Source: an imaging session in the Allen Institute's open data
# One flash late: somatostatin cells in the visual cortex of a mouse watching for change

When a repeating picture is swapped for another, one expects the visual cortex to answer most strongly at the swap and then tire. Most of the inhibitory cells in this recording did something else. Four of the seven gave a modest answer to the first flash of the new picture and nearly twice as much to the second, by which time the mouse had usually made its decision. Only one cell answered in full at once. The remaining two were quiet for minutes at a time, then broke into episodes lasting up to 25 seconds, in which they were most active between the pictures.

All seven carried the same genetic label and lay within 360 µm of one another. Seven cells in one mouse cannot say how common each behaviour is. They do show that cells sharing one label, in one small patch of cortex, can run on several schedules.

## The cells and the task

Somatostatin (Sst) cells are inhibitory neurons that mainly target the dendrites of pyramidal cells, the excitatory cells of the cortex. They collect excitation from many nearby pyramidal cells and return inhibition. They are inhibited in turn by a second class, the VIP cells, which they also inhibit. Their timing therefore helps to decide when pyramidal dendrites are open to input.

The Allen Institute imaged these cells 275 µm deep in primary visual cortex, around the lower part of layer 2/3, in a male mouse aged 145 days. The cells made GCaMP6f, a protein that brightens with the calcium that enters during firing. Activity is given as a percentage of resting fluorescence, which includes much background, so sizes are understated and compare poorly between cells. A response is the rise that follows a flash.

For an hour, a natural picture flashed for 250 ms, with 500 ms of grey between flashes. After a variable number of repeats, typically 23, another of eight pictures took its place, and the mouse earned water by licking. Licking early postponed the change. Now and then a flash was skipped. Five minutes of plain grey came before and after the task, and ten showings of a short film ended the session.

The pictures were familiar from 14 earlier sessions. The mouse caught 63% of changes, but it was impatient: it started a bout of licking about every 4.6 seconds and also licked on 33% of sham changes. It hardly ran, averaging 0.6 cm/s, and it all but gave up in the last four minutes of the task.

A little screen light reached the microscope and was subtracted along with the background glow around each cell.

## Five cells prefer different pictures

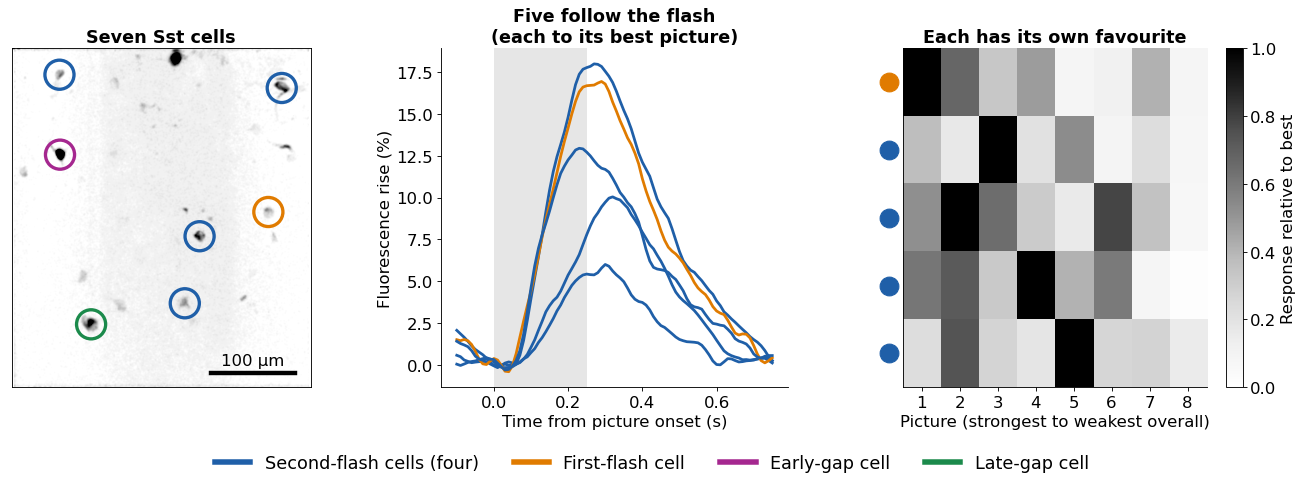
Five cells followed the flashes. Their signals began to rise 70 to 100 ms after a picture appeared and peaked at 230 to 320 ms. Each responded to at least six of the eight pictures, but only two to four pictures drove it to more than half of its best response, which ranged from 5% to 15%. No two cells had the same favourite. From a single flash, these five cells identified the picture 43% of the time on held-out trials, where chance is 12.5%.

Single responses varied widely. Even a cell's favourite picture produced a response clearly above noise on only 30% to 82% of flashes, depending on the cell. One cell typically gave 11% to its favourite but on occasion reached 122%.

The five agreed on one thing. The picture ranked last in the figure barely moved any of them, giving an average of 0.7% against 6.2% for the strongest. Yet the mouse caught 14 of 19 changes to that picture, so a strong response from these cells was not needed for detection.

The likely reason for the different favourites is that each Sst cell samples its own set of pyramidal cells, and so its own features and region of the scene. The weak picture may simply have had little contrast in the part of the visual field that this patch serves, though that is a guess.

## Four cells peak on the second flash

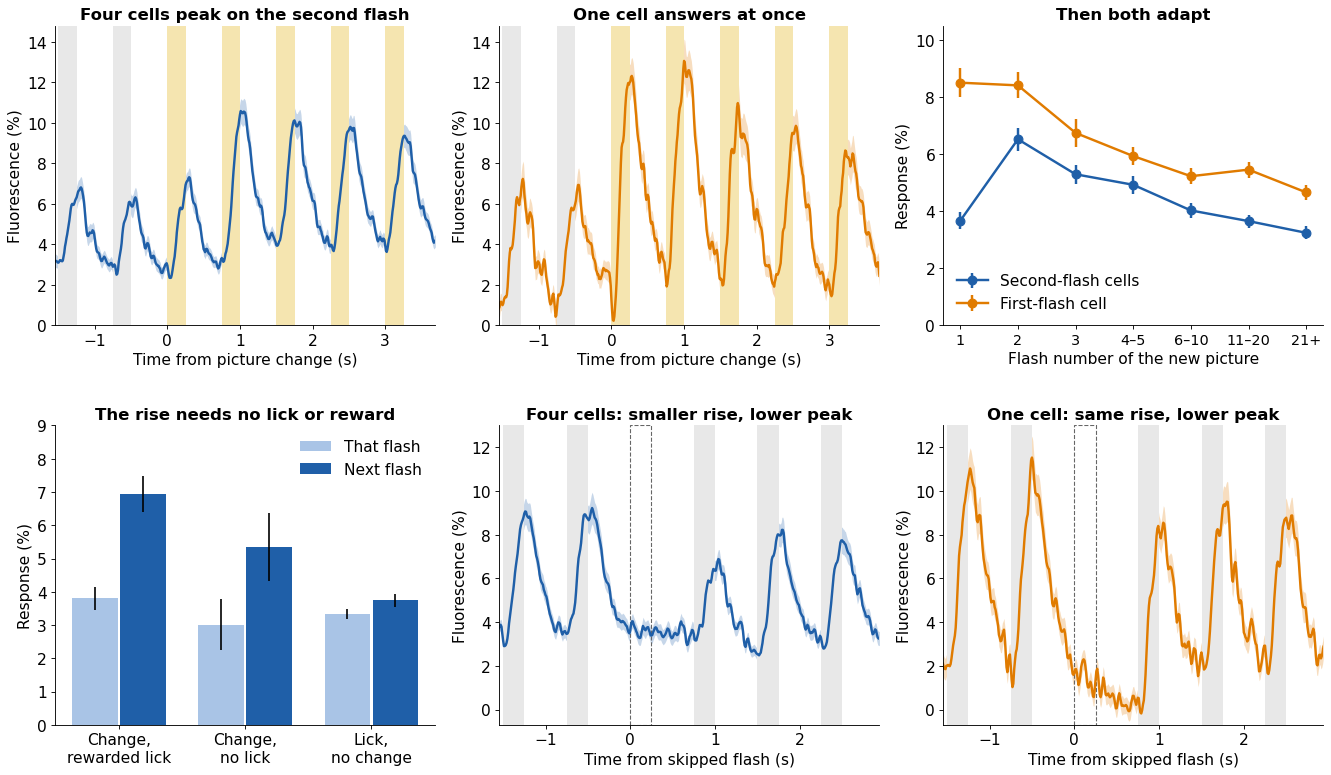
In the upper traces, yellow bands mark the new picture. Across 144 changes, four cells averaged 2.6% to the last flash of the old picture, 3.6% to the first flash of the new one and 6.6% to the second. The second response was 1.8 times the first (95% interval 1.6 to 2.1). The ratio lay between 1.6 and 2.4 in the individual cells, and each increase was significant on its own. The pattern held for every picture but the weakest, and in both halves of the hour. After the second flash these "second-flash cells" adapted, falling to 3.3% beyond the twentieth.

The fifth cell behaved as one would have expected of them all. This "first-flash cell" doubled its response at the change, from 4.6% to 9.0%, gave about the same on the second flash and then declined to 4.9%.

The second flash arrives just as the mouse is drinking and its pupil is widening, so reward or arousal is the obvious explanation. Neither is sufficient. On 36 changes that drew no lick and no water, the four cells still rose from 3.0% to 5.5%. On 32 changes after which the pupil did not widen, mostly the same ones, they rose from 2.9% to 6.1%. Conversely, on 488 occasions when the mouse licked at an unchanged picture, its pupil widened but the response moved only from 3.4% to 3.8%. Pupil, gaze, licking, running and brain motion together accounted for less than a third of the increase.

The background glow between the cell bodies, which probably comes largely from Sst fibres, was already close to its full response on the first flash. So the delay is not contamination from the surroundings. It also warns that four out of five may overstate how common the delay is among Sst cells here.

The mouse's median reaction time was 0.45 seconds, and the second flash begins at 0.75 seconds. The peak of this activity therefore comes too late to guide the choice. Nor did the first-flash responses of the seven cells predict whether a change would be caught.

One possible mechanism is facilitation. Synapses from pyramidal cells onto Sst cells are known to strengthen with repeated use. A new picture recruits a fresh set of these synapses, and the first flash could prime them for the second, provided the priming survives half a second of grey. Slower fatigue of the inputs would then explain the decline. Other work fits this picture. Heintz and colleagues (2022) found that some Sst cells in visual cortex gain strength during a stimulus while others weaken. Hayden and colleagues (2021) found that familiar gratings recruit layer 4 Sst cells, and that the cortex's electrical signature of familiarity is absent on the first presentation and present on the second.

Dendrites served by these four cells may thus get one flash of a changed picture before inhibition peaks. But Sst activity as a whole already rose on that flash, and no pyramidal cells were recorded to test the idea.

## A pause weakens the next response

Skipped flashes, shown in the lower traces of the same figure, test facilitation from another side. If the cells only tired with use, 1.25 seconds of grey should leave them fresher than the usual half second. The opposite happened. Across 134 skips, the four second-flash cells gave 4.9% before the gap and 2.8% after it, a fall of 43%. One flash later they were back at 4.6%. The first-flash cell rose by 7.4% before the gap and by 7.3% after it.

Those rises exaggerate the contrast, because the cells met the returning picture from different levels. During the gap three faded towards rest, including the first-flash cell, and one held its level. One climbed by 2.7%, more than its average response to a real picture, although the climb was half as large when the mouse kept still and did not lick. The peak reached after the gap fell by a quarter in both groups, from 9.2% to 6.9% in the four cells and from 11.5% to 8.6% in the fifth. Allowing for leftover calcium, the four lost about a third of their response and the first-flash cell nearly a fifth. The two groups thus differed only in degree.

Facilitation that fades within about a second could explain both the change and the pause. There is a good rival. In this task, VIP cells ramp up between familiar pictures and climb further when one is skipped (Garrett and colleagues, 2020). They should therefore inhibit Sst cells most strongly just as the pictures resume. This recording cannot separate the two mechanisms, and both may operate.

## Two cells are active in the gaps, in rare long episodes

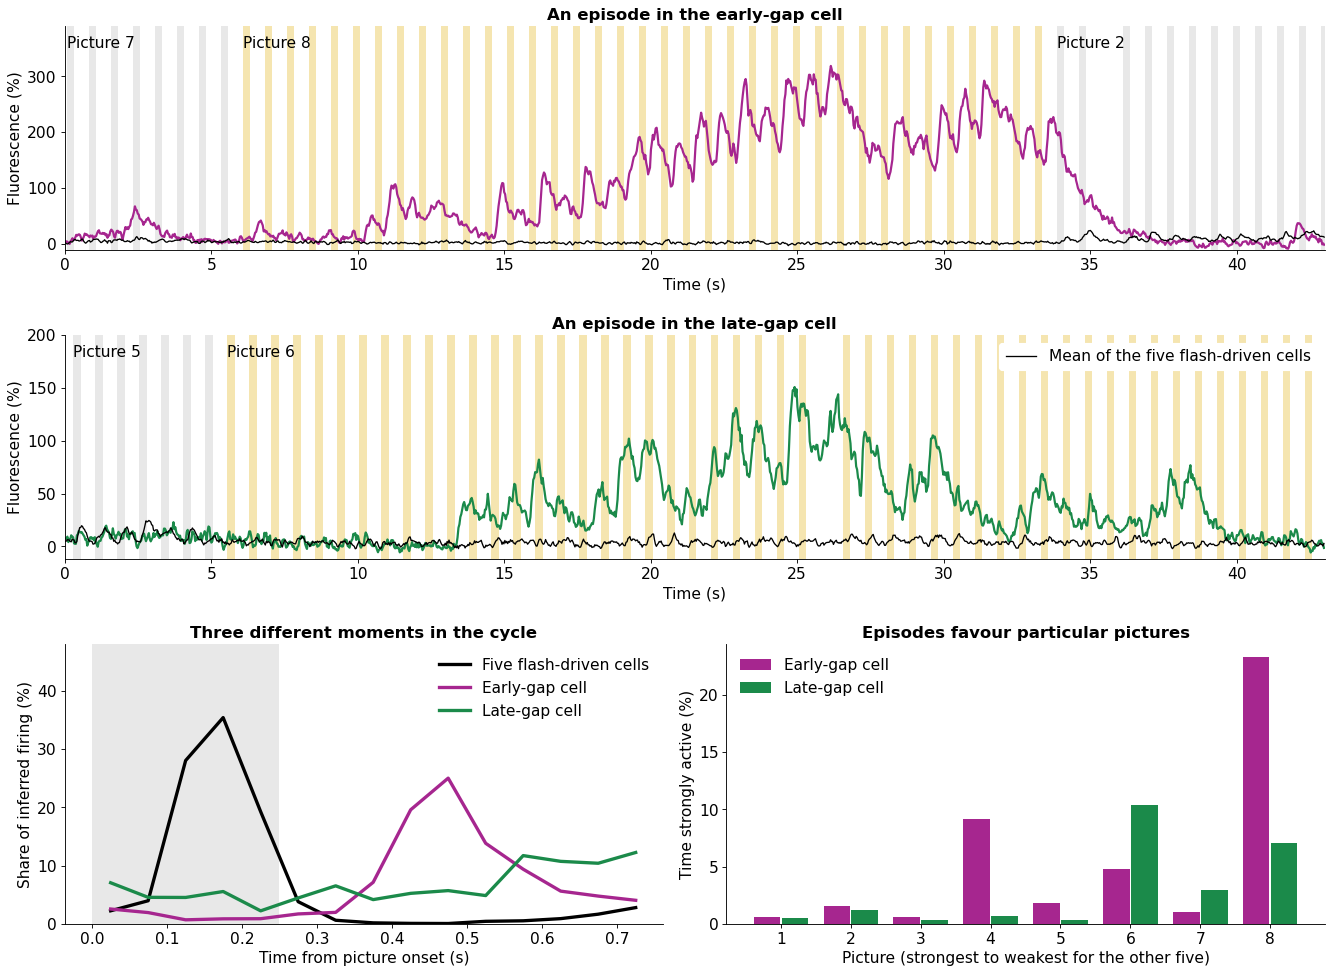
The largest signal of the session came from a cell that was not excited while pictures were on the screen. This "early-gap cell" had 35 episodes during the task, counting stretches of at least a second above 30% and ignoring brief dips. The median episode lasted 3.9 seconds and peaked at 74%. The largest, shown at the top, lasted 25 seconds and averaged 276% over its strongest second. A second, "late-gap" cell had 21 episodes, with a median of 2.5 seconds and a maximum of about 20. The two were strongly active for only 5% and 3% of the hour, yet those stretches held 80% to 90% of the firing inferred from their calcium signals.

Within an episode, activity kept time with the screen. The early-gap cell fell during each picture and surged after it vanished, with 75% of its inferred firing coming 100 to 350 ms after the picture's end. The late-gap cell was looser. It placed 45% of its firing in the last 200 ms before the next flash, a window that covers 27% of the cycle. Its timing varied with the picture, and it also gave small ordinary responses to three pictures.

Brain motion is an unlikely source. The tissue moved about as much during episodes as at other times, and the two cells mostly had their episodes separately. The early-gap cell may be rebounding from inhibition that each picture imposes, or it may be excited by the picture's disappearance. Too few flashes were skipped during episodes to decide.

## The episodes favour particular pictures

Although they were active in the grey intervals, both cells depended on which picture was being flashed. The early-gap cell was strongly active for 23% of the time during runs of the weakest picture, the one that the other five cells ignored. During the three strongest pictures, that figure was below 2%. The four weaker pictures filled 52% of the hour but held 72% of this cell's active time and 89% of the late-gap cell's. The late-gap cell's bias spanned three pictures and rarely arose by shuffling (p = 0.02). The early-gap cell's rested wholly on the weakest picture, which held half of its active time; its second choice was a middling one. On the nine occasions when the picture changed in mid-episode, the two cells' activity fell by 75% to 88% within three seconds. When the picture stayed the same, it fell by about a fifth.

Arousal or movement seems to help start the early-gap cell's episodes: 69% began close to the start of a licking bout, against 40% by chance, and the pupil was about 10% wider during them. Time mattered too. This cell had episodes in nine of the first ten runs of its best picture and in none of the last ten, and its count fell from 27 in the first half-hour to 8 in the second. It still reached 145% in the task's last two minutes, but its resting brightness above background had risen by half, so a shift in focus or in the cell's condition may have contributed. The late-gap cell kept a steady rate, with 10 and 11 episodes, and showed no clear link to licking.

One reading is that these cells receive a slow drive that strong pictures veto by recruiting inhibition. Eight pictures are too few to establish that, and each cell may simply have favourites of its own. During episodes the five flash-driven cells responded about as usual for that picture, so there is no sign that the two groups inhibit each other directly.

Activity between familiar pictures and a liking for weak stimuli are both known traits of VIP cells (Garrett and colleagues, 2020; Millman and colleagues, 2020). They are surprising under an Sst label. These two could belong to an unusual Sst subtype. This mouse line also labels a small percentage of other neurons, but those reported were fast-spiking parvalbumin cells, not VIP cells (Hu and colleagues, 2013).

## Responses grow with arousal, and preferences last

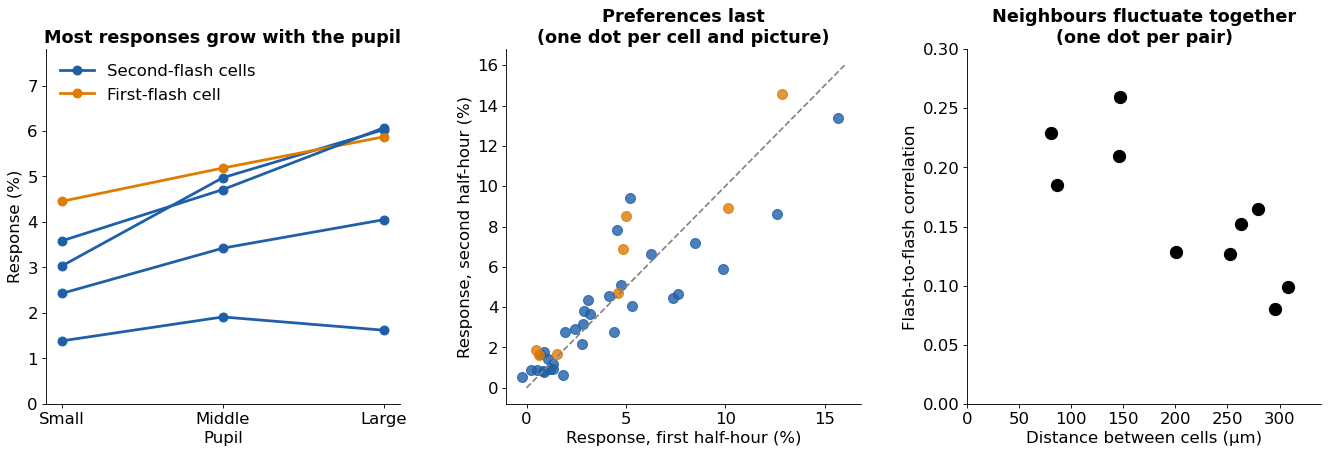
For the same picture, the five flash-driven cells responded 59% more strongly in the third of flashes with the widest pupil than in the third with the narrowest. The effect was clear in four cells, and it was just as large when the mouse was neither moving nor licking. It came mostly from the second half-hour, when the pupil swung more widely and the mouse worked less steadily: responses then doubled, against a gain of only 11% in the first. Cells differed greatly too. One tripled its response to its favourite picture, from 6.6% to 21.9%, while the first-flash cell went only from 12.1% to 13.4%. About half of the overall effect remained after allowing for gaze, movement, adaptation and time in the session.

Running is known to increase Sst activity during visual stimulation (Pakan and colleagues, 2016). Here a similar increase appeared without running. It goes against the simplest scheme, in which arousal excites VIP cells and so silences Sst cells. Stronger pyramidal input, or direct excitation by neuromodulators, may outweigh that inhibition.

Preferences largely survived these swings. Each cell's profile across the eight pictures correlated at 0.75 to 0.97 between the two half-hours. Three cells kept their favourite, while the two most broadly tuned cells switched to another picture that already drove them well. Such stability is what one would expect if preference is set by wiring that changes slowly.

The five also fluctuated together from flash to flash, with an average correlation of 0.16 once the picture was accounted for, and 0.13 after allowing for behaviour and flash number as well. Pairs closer than 150 µm averaged 0.22, and pairs more than 250 µm apart averaged 0.12. Similarity of picture preference showed no such trend. Neighbours probably share local input without sharing a favourite. With only ten pairs, however, the distance effect is a hint.

## Grey screen and film separate the cells again

Three of the flash-driven cells seemed to need visual input. They were the three that faded during skipped flashes, and they were never strongly active in ten minutes of plain grey. The film drove them to peaks of 42% to 55%, more than twice the average level reached with their best flashed picture, although the mouse was by then motionless with a small pupil. Their time courses correlated at 0.64 to 0.71 between showings. Sustained input gives calcium longer to accumulate, which may explain the size. These three were neighbours, so their likeness may contribute to the distance effect.

The early-gap cell did the reverse. It was strongly active for 39% of the opening grey period and almost silent throughout the film. The flash-driven cell that held its level during skipped flashes was also busy in the opening grey, for 36% of the time. In the closing grey period, when the mouse was mostly still, they were active for only 3% and 0.5% of the time. State and elapsed time cannot be separated in that comparison, but the early-gap cell did revive on the two occasions when the mouse stirred and its pupil widened most. The late-gap cell, for its part, followed the film reliably (0.58), so even the two gap cells were not alike.

An average of these seven cells would hide most of this. In this patch of cortex, the Sst signal depended on which picture was shown, on whether it had also been shown a moment earlier, and on how alert the mouse was. Each cell weighed those three things differently.

